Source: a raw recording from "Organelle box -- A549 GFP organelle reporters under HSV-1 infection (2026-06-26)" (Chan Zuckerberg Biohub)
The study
Live A549 human lung adenocarcinoma cells, each well carrying one GFP-tagged organelle marker, are left uninfected or infected with mCherry-tagged herpes simplex virus 1 at MOI 3 and filmed by spinning-disk confocal.

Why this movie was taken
It is one of 9 uninfected control fields for the H2BC21 marker, for comparison with 32 infected fields (wells B2, C2). Nobody chose it for what it shows, and fields of one well may overlap. Top left: GFP-tagged H2BC21 (chromatin marker), maximum projection that may not span the cells' whole depth. Top right: label-free phase, one plane. Bottom left: the virus's mCherry channel, one plane, same fixed contrast as the infected movies. Bottom right: Hoechst (DNA), one plane. There are 7 frames, at 0, 3, 6, 9, 12, 15 and 18 h after virus was added to the infected wells; none was added here. 0.352 µm per pixel. Fluorescence is shown with gamma 0.7 and the brightest parts can saturate. Bleaching, drift and focus are uncorrected. Cells can move, divide or detach unseen between frames.

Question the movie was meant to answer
Without virus, how do the cells, their chromatin and their nuclei look over 18 h, and does anything change?

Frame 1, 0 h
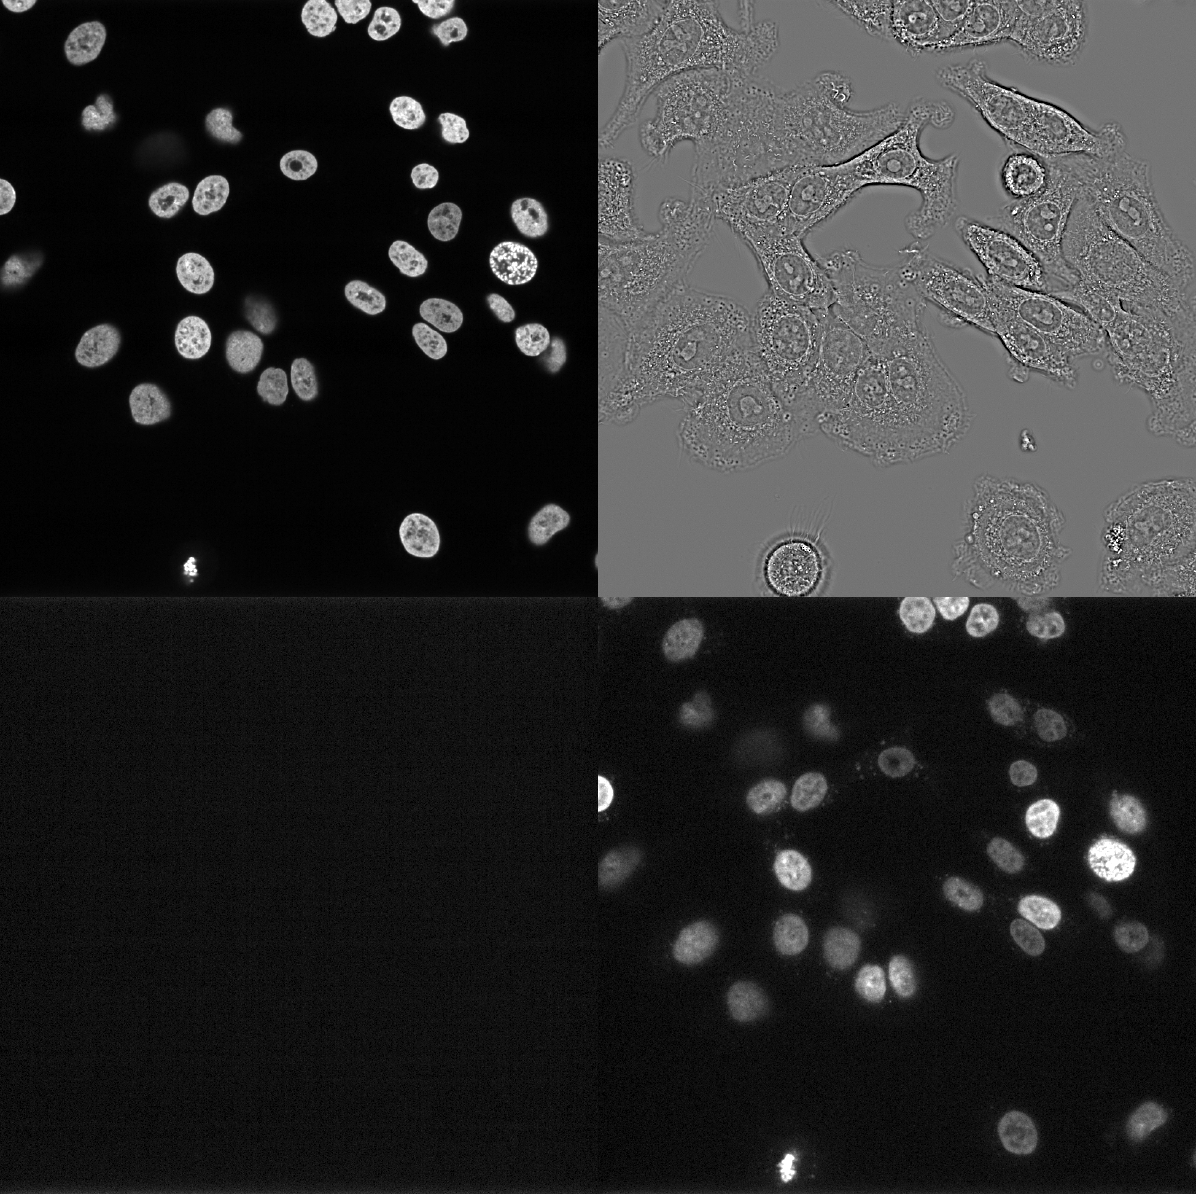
These are A549 lung adenocarcinoma cells, an epithelial line that crawls, spreads and divides in culture. H2BC21-GFP is a core histone built into nucleosomes, so it maps chromatin, while Hoechst reports the DNA itself. HSV-1 replicates in the nucleus and, in other work, its replication compartments push host chromatin to the nuclear rim. This virus-free well asks how much chromatin and cell shape change over 18 h through growth, division and imaging alone.

At 0 h the culture looks healthy and is cycling. Most cells are flat and spread in loose islands with open substrate between them, and several have broad ruffled margins. Their nuclei are smooth ovals with fine-textured chromatin and H2B-poor holes that match the nucleoli seen in phase. One large nucleus carries coarse condensed clumps in both H2B and Hoechst, with strong DNA signal, probably prophase after DNA replication. In the open area, a rounded cell tethered by retraction fibres holds a small, intensely compact chromatin mass. That suggests mitosis, perhaps a plate seen edge-on, but its small, lumpy form leaves a dying cell possible. Another small, rounded cell has a compact interphase-like nucleus and may be weakly attached. The virus's mCherry channel is blank, as expected.

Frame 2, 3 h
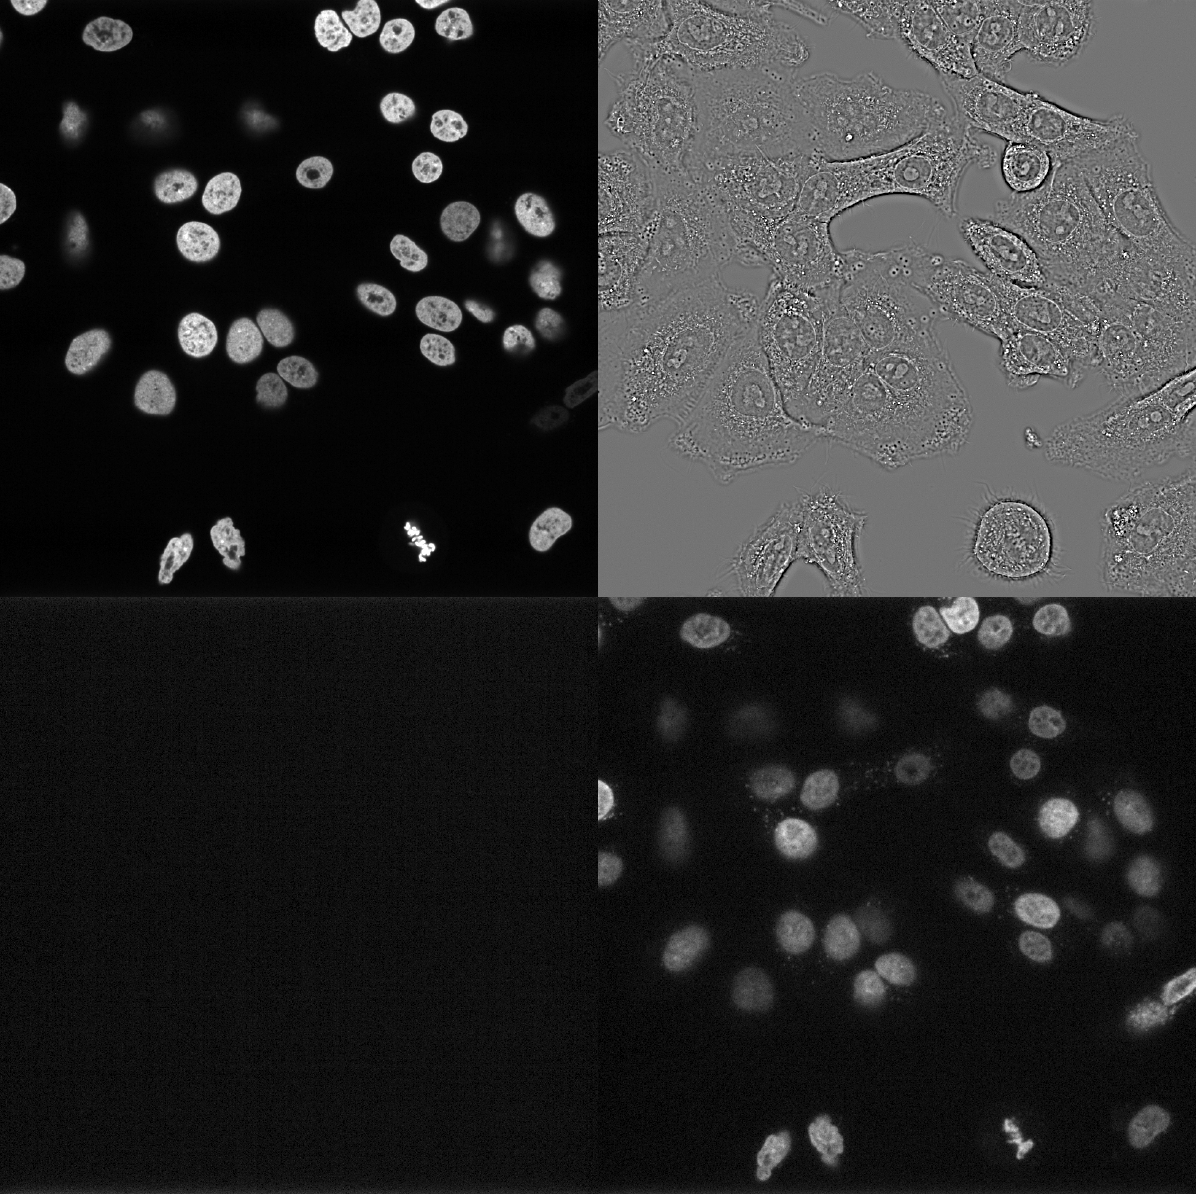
Cell division is the main change over these 3 h. Where the tethered round cell stood, two spread cells now sit side by side, each with decondensed, lobed chromatin. That cell was therefore in mitosis at 0 h, not dying. The uneven daughter nuclei probably reflect recent nuclear reassembly and respreading.

The isolated flat cell nearby has meanwhile entered mitosis. It has rounded up on retraction fibres, and its oval interphase nucleus has become a crooked, very compact bar in both H2B and Hoechst, consistent with late prometaphase or metaphase seen edge-on. The clumped nucleus is gone, with two less condensed nuclei near its former place. They are probably its daughters, although the division itself fell between frames.

Other nuclei that are in focus keep their fine texture and nucleolar holes while their cells crawl and reshape; several in the flattest cells are too blurred to judge. Two elongated nuclei now near the edge have clear Hoechst but weak H2B-GFP, probably low reporter expression. The small rounded cell keeps its interphase nucleus, and mCherry remains blank.

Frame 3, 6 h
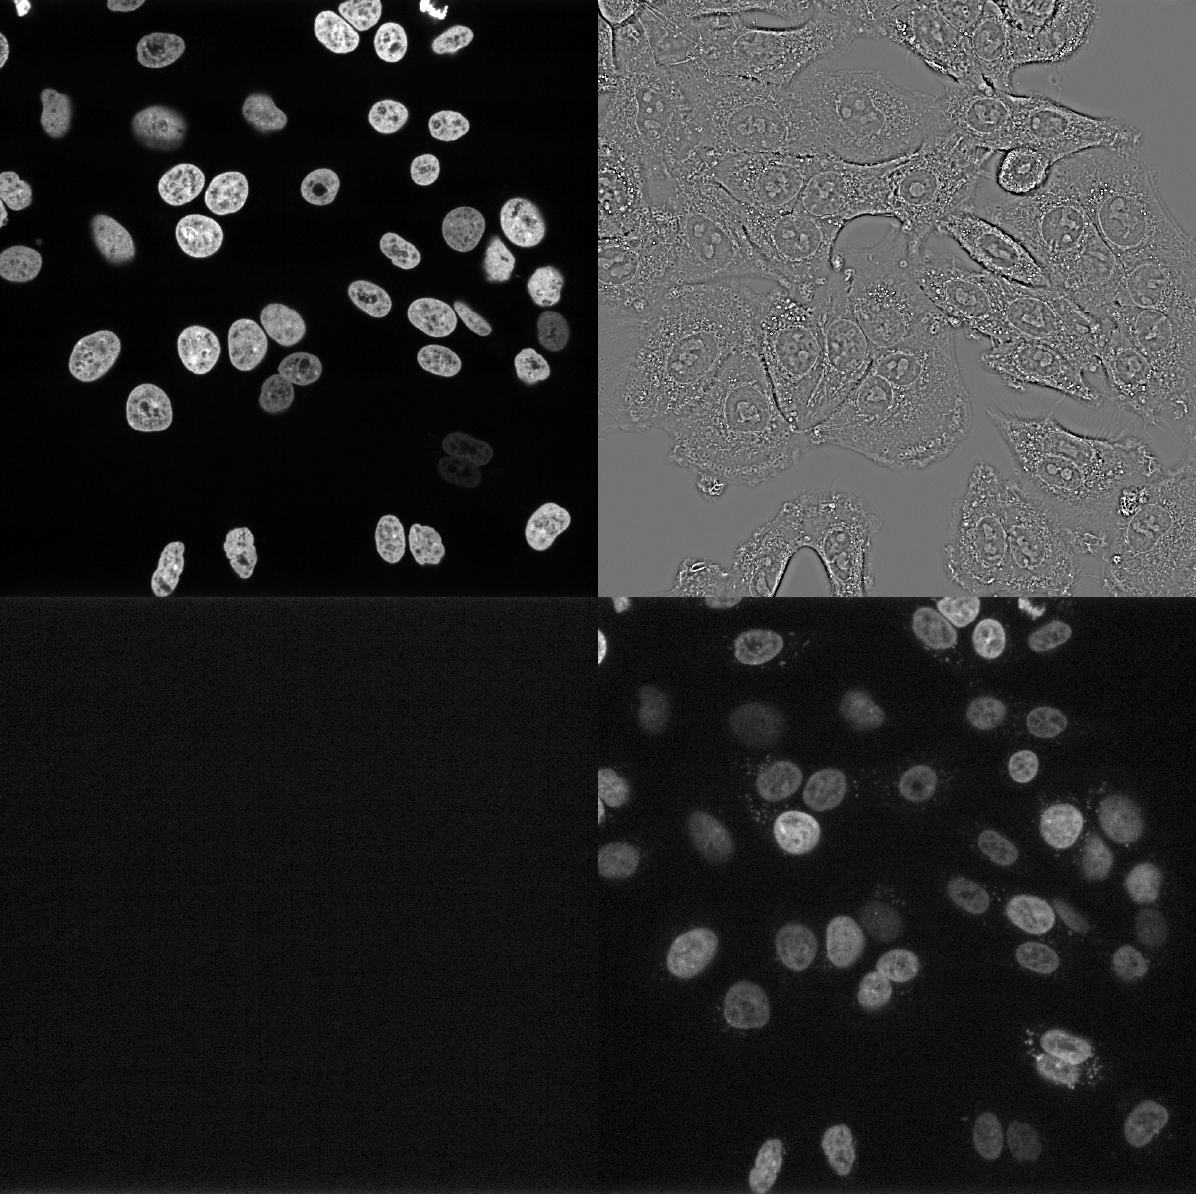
The rounded mitotic cell has completed division. Its compact chromosome bar is replaced by two decondensed H2B nuclei in adjacent, flattened cells, so chromosome separation, nuclear reassembly and respreading all fit within 3 h. The earlier daughter pair remains attached and spread, but its nuclei are still lobed. Their shape therefore outlasts early reassembly and may reflect uneven chromosome packaging or cell shape. New compact chromatin in H2B and Hoechst at two places on the field's edge suggests further mitoses, though both are cut off.

The weakly H2B-labelled pair has crawled inward together by roughly 40 µm, about 14 µm per hour on average. Both nuclei now seem to share one cell body, so it may be binucleate, although two overlapping cells remain possible. Elsewhere, cells have spread into the gap inside the main island.

Many nuclei look crisper, with clearer nucleolar holes, but several were blurred at 3 h, so this is mostly focus, not chromatin remodelling. mCherry remains blank.

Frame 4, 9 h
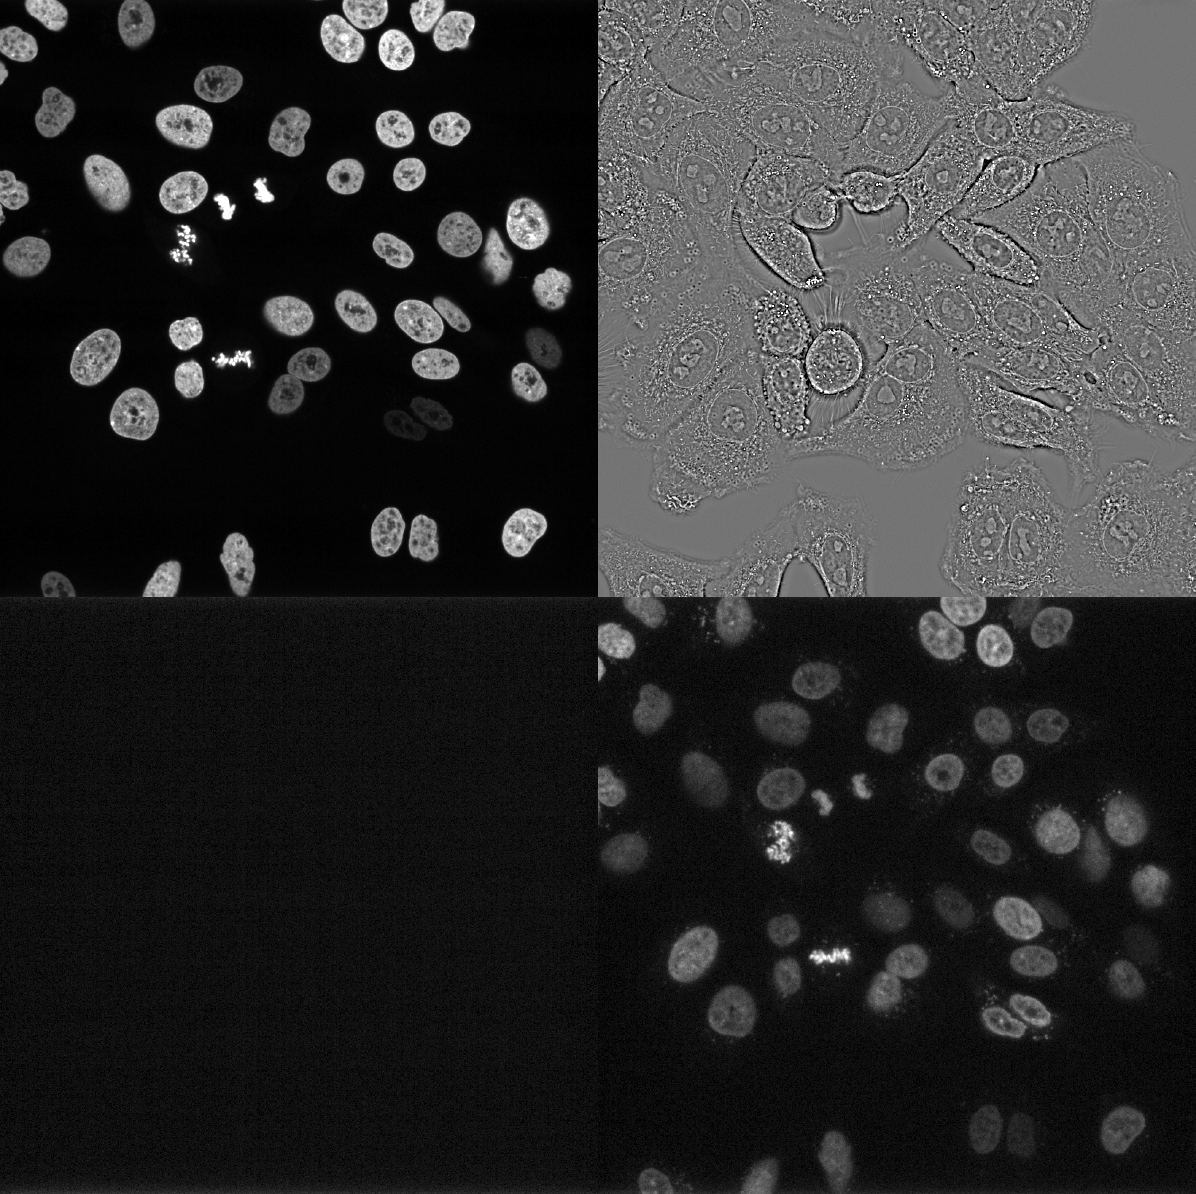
Several neighbouring cells in the main island pass through mitosis in these 3 h, leaving them at different stages. Two smooth-nucleated cells at its centre are replaced by three nuclear figures. One has divided, giving two small decondensed nuclei in cells still respreading; the other has rounded on retraction fibres, with its chromosomes in a ragged plate, so late prometaphase or metaphase. Just above, another cell has split its chromosomes into two compact masses lying in two rounded bodies joined by a narrow neck, which is telophase and cytokinesis. Its neighbour, whose Hoechst was strong at 6 h, probably after DNA replication, now has clumped chromosomes and no visible nuclear outline, consistent with prometaphase before full rounding. The clustering could reflect shared lineage or chance.

The small round cell, which I suspected was weakly attached, has elongated and spread, so it is viable. The weak-H2B pair moves together again, favouring one binucleate cell. Interphase nuclei keep their nucleolar holes, and mCherry stays blank, so this strong chromatin compaction is virus-free cell cycling.

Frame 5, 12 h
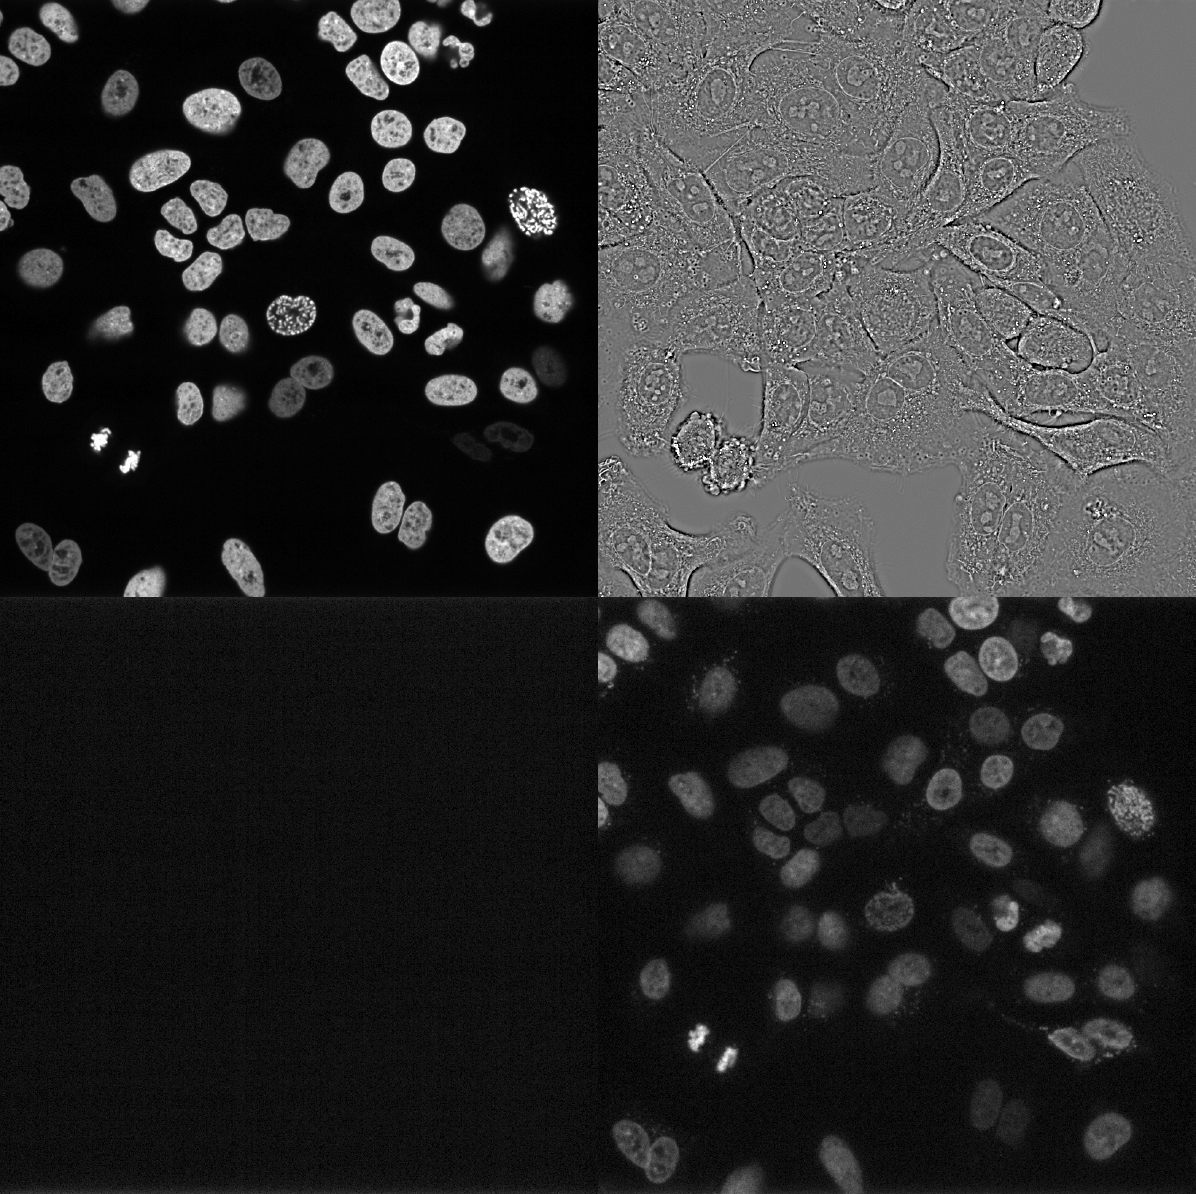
Proliferation continues in several waves. The mitotic figures present at 9 h have all finished: the telophase pair and the clumped prometaphase cell are replaced within a tight cluster of six small, decondensed nuclei, more than the four those two would yield, so the smooth-nucleated neighbour between them probably divided unseen. The ragged plate is also gone; its daughters and the earlier pair make four nuclei in two neighbouring pairs.

New cells are entering or leaving mitosis. At the island's lower edge, a flat cell is now two compact chromatin masses in adjoining, blebbing bodies, in late division; its departure from the sheet probably helped open the gap beside it. The strong-Hoechst nucleus farther right has become two lobed, partly ring-like nuclei, typical of chromatin just reassembled after telophase. Two similarly lobed, broken-ring nuclei in rounded cells at the top edge are probably another fresh daughter pair. Two other nuclei have condensed into discrete threads and grains within a preserved oval outline, which is prophase.

The weak-H2B pair travels together again in one stretched cell, further supporting binucleation. mCherry stays blank, so repeated imaging has not blocked cycling.

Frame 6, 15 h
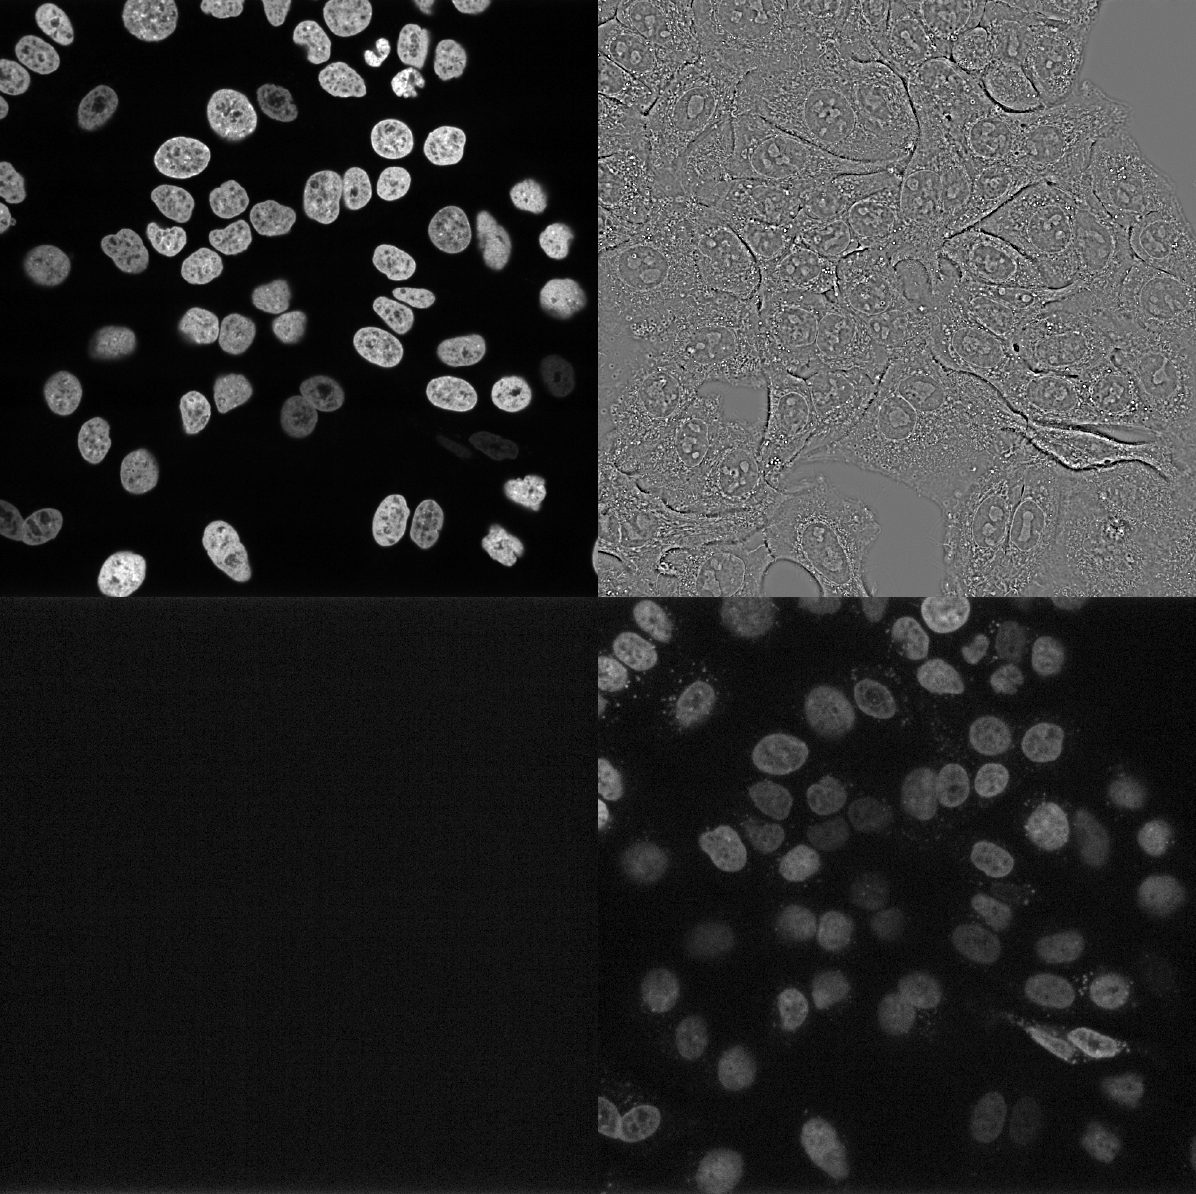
All the divisions caught at 12 h have finished, and no condensed mitotic chromosomes remain in view. This is not a pause in division, because freshly divided cells show that several mitoses began and ended within these 3 h. Each prophase nucleus has been replaced by two smaller, decondensed H2B nuclei, so those cells condensed, segregated and rebuilt chromatin within 3 h. The blebbing late-division pair has flattened into two cells with smooth nuclei, and their respreading has helped shrink the gap in the island.

The large oval nucleus near the lower edge has given way to two ragged, lobed nuclei in flat cytoplasm, probably fresh daughters of an unseen mitosis. At the top, two small, bright, notched nuclei in compact rounded cells flank the place where a large, strong-Hoechst nucleus lay, so they are probably its daughters just leaving mitosis. By contrast, the ring-like pair farther down has rounded into ovals with clear H2B-poor holes, consistent with re-forming nucleoli, so lobing can resolve within 3 h.

The probable binucleate cell has narrowed, and both its nuclei are more elongated with it. mCherry remains blank.

